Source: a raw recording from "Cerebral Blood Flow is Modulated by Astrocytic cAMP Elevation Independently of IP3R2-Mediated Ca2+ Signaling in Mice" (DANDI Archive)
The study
Astrocytes wrap the brain's blood vessels. The authors ask whether a rise in astrocyte cAMP changes vessel diameter, and whether this needs calcium release through the IP3 receptor type 2. bPAC, an enzyme that makes cAMP under blue light, was expressed in mouse cortical astrocytes by AAV. Controls, IP3R2 knockouts, startle and whisker stimulation are comparisons.

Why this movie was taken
It is one of many recordings, from the control group for the bPAC mice; what the controls express besides the indicator is not stated. Male C57BL/6j mouse, 11 weeks, ketamine-xylazine anaesthesia, somatosensory cortex from above, one-photon macroscope. Left: fluorescence of a red astrocytic calcium indicator (brighter when calcium rises); vessels are dark, single cells are not resolved. Right: smoothed change from the first 14 s (mid-grey none, black -20%, white +20%). Blood volume, movement and bleaching also alter brightness; neither motion nor bleaching is corrected. A 25 ms blue pulse is expected at about 14 s, but is not stored or clearly visible. The clip is an excerpt, 0 to 89.4 s, 150 frames 0.6 s apart, each averaging 3 raw frames. Scale not recorded; orientation may be rotated or mirrored.

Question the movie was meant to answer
Does brief blue light alone change the astrocyte calcium signal or the vessels in a control mouse, and if so when and where?

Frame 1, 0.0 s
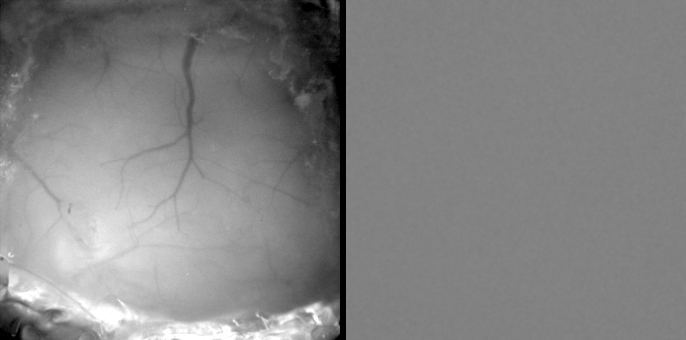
Astrocytes in the somatosensory cortex of this anaesthetised mouse are at rest, surrounding a vascular tree whose tone they may help to set. Their endfeet wrap vessels within the tissue, while smooth muscle in arterial walls and pericytes on capillaries control diameter. In other work, noradrenaline released during arousal acts on Gq-coupled receptors, and IP3 then opens IP3R2 to release calcium from astrocyte stores. Ketamine-xylazine generally dampens such signalling, so a quiet baseline is expected.

The indicator reports calcium pooled over many astrocytes, giving a diffuse glow. Surface vessels stand out as dark because haemoglobin absorbs light; one large trunk tapers into finer branches, though this view alone cannot tell artery from vein. The change map is almost uniformly neutral, with no vessel outline, so calcium signal and blood volume are both close to their average for the first 14 s. That does not give the absolute calcium level.

The coming pulse tests light itself, presumably without bPAC to make cAMP. Blue light alone has dilated vessels in other studies, and some red indicators brighten under it directly. A later change would therefore need its timing and its relation to vessels examined before being called astrocytic calcium.

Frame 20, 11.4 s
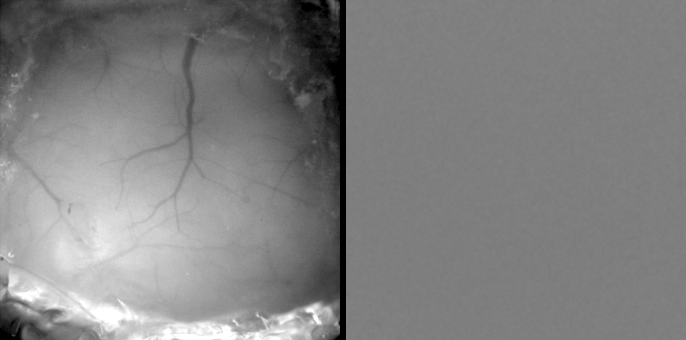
The astrocyte network stays quiet through the baseline, with no calcium wave or regional rise across the cortex. The indicator signal drifts down by only about 0.4% in the central cortex, while the dark border of the field hardly changes. A slow loss that follows the fluorescent tissue, with no focus, fits indicator bleaching better than a dimming lamp, which would affect both alike. Slightly lower resting calcium or a slight rise in blood volume cannot be excluded.

The vessels also hold their tone: the large trunk and its branches keep the same calibre and course, and no vessel outline appears in the map, so neither a clear diameter change nor tissue movement occurred. Smooth muscle is probably balanced at a steady resting contraction under the anaesthetic. Small calcium events in single processes or endfeet could still be happening, because pooling over many cells would average them away. This gives a stable reference just before the expected pulse, against which a fast or localised change would stand out.

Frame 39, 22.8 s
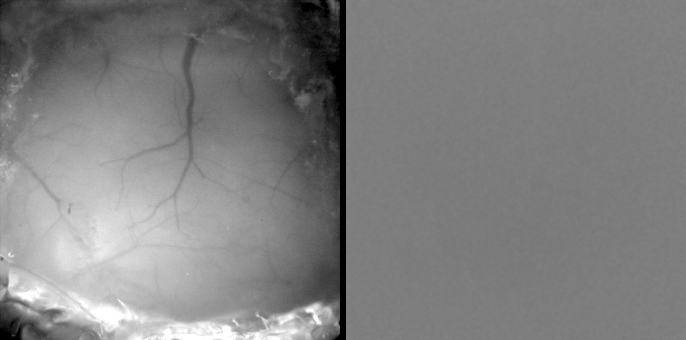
The astrocytes show no detectable calcium response during the roughly nine seconds after the blue pulse was due. Their pooled signal falls by another 0.4% in the central cortex, continuing its baseline rate of about 0.04% per second with no break at 14 s, which still favours bleaching. In other work, calcium release through IP3R2 usually builds within seconds of Gq-receptor activation, so a large, synchronous release should probably have appeared by now. Blue-light brightening of the indicator itself is also not evident.

The vessels do change briefly. From about 15 to 20 s the trunk and its upper branches darken by roughly 0.1% relative to the tissue beside them, most at 17 to 18 s, and by about 22 s the trunk is instead about 0.2% paler than that tissue. Slightly more blood in these vessels, through a very small dilation or spontaneous vasomotion, could cause the dip, but the trunk's calibre does not change by more than about 1%. Light alone relaxes arteriolar smooth muscle from about 0.5 mJ (PMC5290324). The energy here is not given and the pulse cannot be confirmed, so timing alone does not make this a light response.

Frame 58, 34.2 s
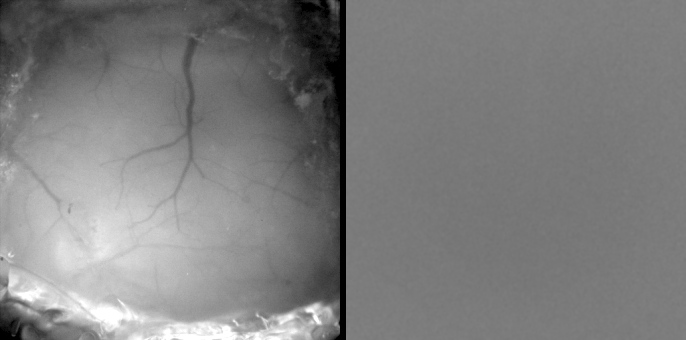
The astrocytes remain without a detectable calcium response some 20 s after the pulse was due. No rise begins late or spreads through the network, which narrows the possibility of a slow calcium response. The indicator signal only keeps sinking, by about 0.6% over this interval in the central cortex and about half as much toward the trunk's wide end. Faster bleaching where excitation is strongest would probably give this broad gradient. The dark border now dims slightly too, so a small part of the fall is probably a change in illumination. A small rise in capillary blood volume could add to it, since haemoglobin absorbs light, but brightness alone cannot separate these.

The trunk and branches keep their calibre. The vessels stay about 0.1 to 0.2% paler than the tissue beside them, too little to stand out in one frame but clear when several are averaged, and the trunk's trace weakens briefly around 30 to 33 s. This second, smaller dip comes with no pulse due, which suggests spontaneous fluctuation in vascular blood content. In other work, arterioles dilate within a few seconds of local neuronal activation, so a large response of that kind should already have appeared.

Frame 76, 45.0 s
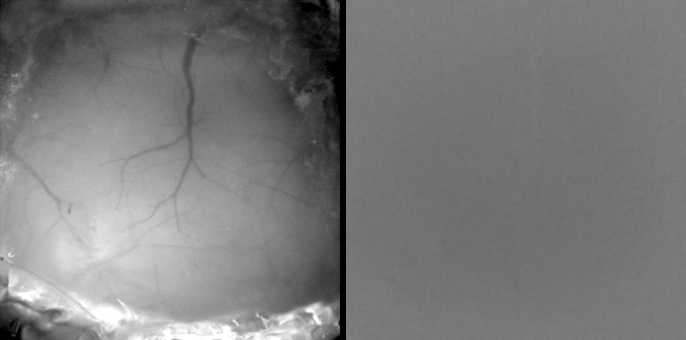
The astrocytes still show no detectable calcium rise about 31 s after the pulse was due. The signal instead sinks faster than before, by about 0.8% in the central cortex since 34 s, near 0.07% per second against 0.04% earlier. About 0.3% of this is shared by the dark border, so dimmer illumination probably accounts for most of the speeding-up. The rest follows the fluorescent tissue and has no focus, so continued indicator bleaching remains the simplest explanation, with a small rise in tissue blood volume or a slow fall in resting calcium not excluded.

The trunk now shows faintly in the change map, about 0.3% paler than the cortex beside it, and averaging brings out its branches and the side vessel at a little under 0.2%. The trace has been growing since about 20 s, roughly in step with the tissue's decline. It probably arises because light over the vessels includes more background that does not bleach, so fading there is proportionally smaller. Slightly less blood in the vessels could add to it. The trunk's calibre does not visibly change and the brain does not move measurably, so this is not good evidence that smooth muscle altered its tone.

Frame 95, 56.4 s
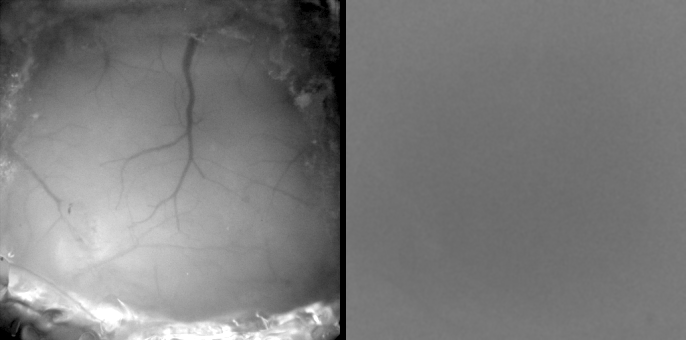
The astrocytes still show no detectable calcium rise some 42 s after the pulse was due. Their pooled signal falls by about 0.4% and remains lowest in the central cortex. A slow, broad decline still fits indicator bleaching best, with small changes in resting calcium or blood volume not excluded.

The trunk's pale trace is hard to see in this one frame, but averaged over neighbouring frames it persists at 0.2 to 0.3%, with its branches and the side vessel also paler than nearby tissue. A lasting trace agrees with unbleached background over the vessels, and a passing tissue shift would not hold it. The trunk keeps its calibre, so smooth muscle shows no sustained change in tone.

A small patch near the end of the side vessel has lost about 0.6% less signal than the adjacent central cortex. It lies over mottled, bright tissue, and the difference has built up gradually, in proportion to the general decline and without spreading. It therefore probably reflects background that bleaches less, not a local astrocyte calcium event.

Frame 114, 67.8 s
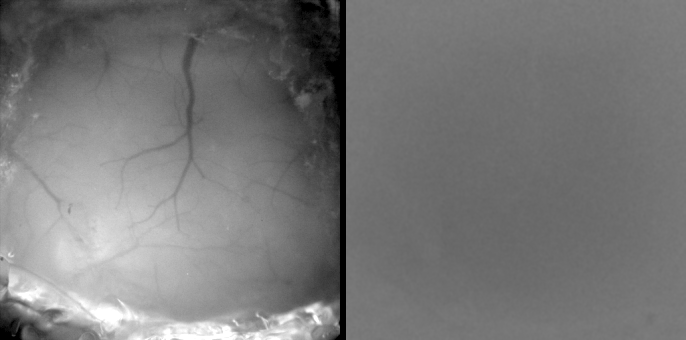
The astrocytes still show no detectable calcium rise about 54 s after the pulse was due. Their pooled signal sinks by about 0.6% more, most in the central cortex, with no onset, focus or spread. About half as much is lost at the dark border, so slightly dimmer illumination probably adds to bleaching. A slow fall in resting calcium or a small gain in blood volume would look similar.

The trunk remains about 0.25% paler than the cortex beside it, with weaker traces over its branches and the side vessel, while their calibre looks unchanged. The trace has held steady since 45 s and has not reversed, which continues to favour unbleached background over the vessels. None of this requires smooth muscle to change tone.

The paler patch near the end of the side vessel stays in place, and its difference from the adjacent cortex grows to about 0.7%. Its loss remains a nearly constant fraction of the cortex's loss, so a fixed difference in bleaching or background fits better than a transient calcium event in local astrocytes.

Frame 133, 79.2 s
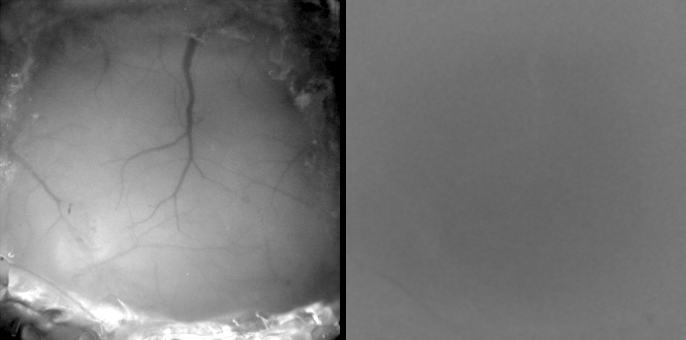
The astrocytes still show no detectable calcium rise about 65 s after the pulse was due. Their pooled signal falls by about another 0.5%, still lowest in the central cortex, so continued bleaching remains the simplest reading. A small fall in resting calcium or gain in blood volume could hide within it.

The trunk's pale trace strengthens from about 0.3% to 0.4% around 74 to 76 s and then holds, with weaker traces over its side branch and the separate side vessel. The brain does not shift measurably, so movement does not explain this. Unbleached background over the vessels would give the slow growth. The faster step could mean slightly less blood in the vessels, through mild constriction or spontaneous vasomotion, but it comes a minute after the pulse was due.

No vessel visibly changes calibre; the trunk's width stays within about 1% of its baseline. The pale patch near the side vessel's end does not spread, and its difference from the adjacent cortex grows only slowly, to nearly 0.9%, giving no sign of a local astrocyte calcium event.

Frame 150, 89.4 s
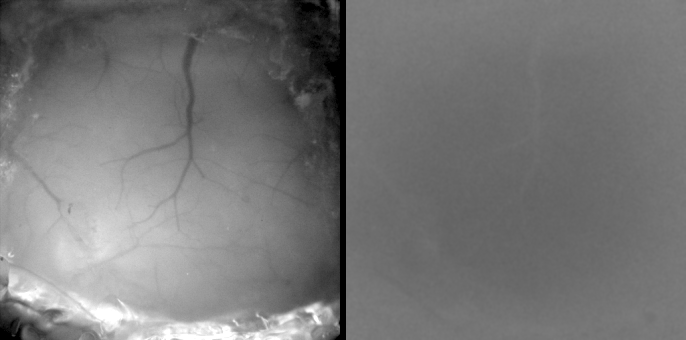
The astrocytes end the clip, about 75 s after the pulse was due, without a detectable calcium rise. Their pooled signal sits nearly 4% below baseline in the central cortex and has almost levelled off since 79 s. Over the same time the dark border brightens by about 0.3%, so relative to it the cortex is still fading at about its usual rate. A small shared rise in illumination therefore probably masks continued bleaching. Resting calcium need not have stabilised.

The trunk, its side branch and a lower branch now leave the clearest pale trace of the movie, about 0.5% over the trunk. It has grown roughly in step with the fading cortex since about 20 s, as expected if light over vessels includes more background that does not bleach. Poorer focus would broaden the trunk, yet its measured width is about 1% narrower than at baseline, too small a change to establish constriction. Slightly less blood in these vessels could contribute, but this late change has no timing link to the pulse.

This control recording therefore shows no clear light-evoked astrocyte response. The vessels' brief darkening at 15 to 20 s is too small to attribute to light from one trial, and pulse delivery is unconfirmed.

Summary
Astrocytes surround cortical vessels with endfeet, while smooth muscle and pericytes set vessel diameter. In other work, Gq-coupled receptors release astrocyte calcium through IP3R2, and arousal is a strong trigger; ketamine-xylazine generally dampens this. Here the pooled astrocyte signal stayed quiet, with no wave, focus or abrupt rise before or after the pulse expected at 14 s. It sank at about 0.04% per second from the baseline onward, ending nearly 4% below baseline in the central cortex. Faster sinking at 31 to 46 s and levelling after about 76 s were largely shared with the dark border, so they probably reflect illumination. Bleaching probably explains most of the rest, though falling resting calcium or rising blood volume could contribute.

The vessels kept their calibre within about 1%. The trunk and upper branches darkened by roughly 0.1% relative to nearby tissue at 15 to 20 s, then recovered. From about 20 s the vessels became gradually paler than the cortex beside them, reaching about 0.5% over the trunk by 89.4 s, roughly in step with the cortical fading. Unbleached background over the vessels probably explains most of this; altered smooth muscle tone is possible but not shown.

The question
The movie answers this partly. Astrocytes show no clear calcium response to blue light: by 22.8 s, about 9 s after the expected pulse, the signal has only continued the slow decline of the baseline, and no rise follows. In a bPAC mouse of the same study the same signal rose about 8% by 24 s, so a response of that size would have been obvious. Vessels show no resolvable calibre change. Their brief darkening, greatest 3 to 4 s after the expected pulse, is the largest such dip in the clip, but a weaker one occurs at 30 to 33 s without a pulse. A similar dip is clear in one other control mouse at the same time and not clear in another recording of this mouse. It may therefore be a very small light effect or spontaneous vasomotion. Pulse delivery is unconfirmed, single cells are unresolved, and one control recording cannot exclude a weak effect of light.

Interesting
First, the vessels darkened briefly just after the expected pulse. Arteriolar smooth muscle can relax to light alone, above about 0.5 mJ (PMC5290324), and a slight dilation would fit; spontaneous vasomotion is as likely. My confidence in the dip is high, and in a light effect low. Averaging many confirmed pulses against sham trials, with two-photon diameter measurements, would test it.

Second, the vessels became paler as the indicator faded most in the central cortex. Another anaesthetised recording of this mouse develops the same pattern, which favours bleaching over a constant background; late mild constriction is possible. My confidence in the pattern is high, and in constriction low. Imaging a calcium-insensitive red protein and measuring haemoglobin absorption would separate these.

Third, a patch near the side vessel's end lost less signal than adjacent cortex, by about 0.6% at 54 s and nearly 1% at the end, always in proportion to the general fading. It recurs in another recording of this mouse, so it is a fixed feature, perhaps altered tissue or indicator expression. My confidence that it is an astrocyte calcium event is very low. GFAP and indicator histology would show what differs there.

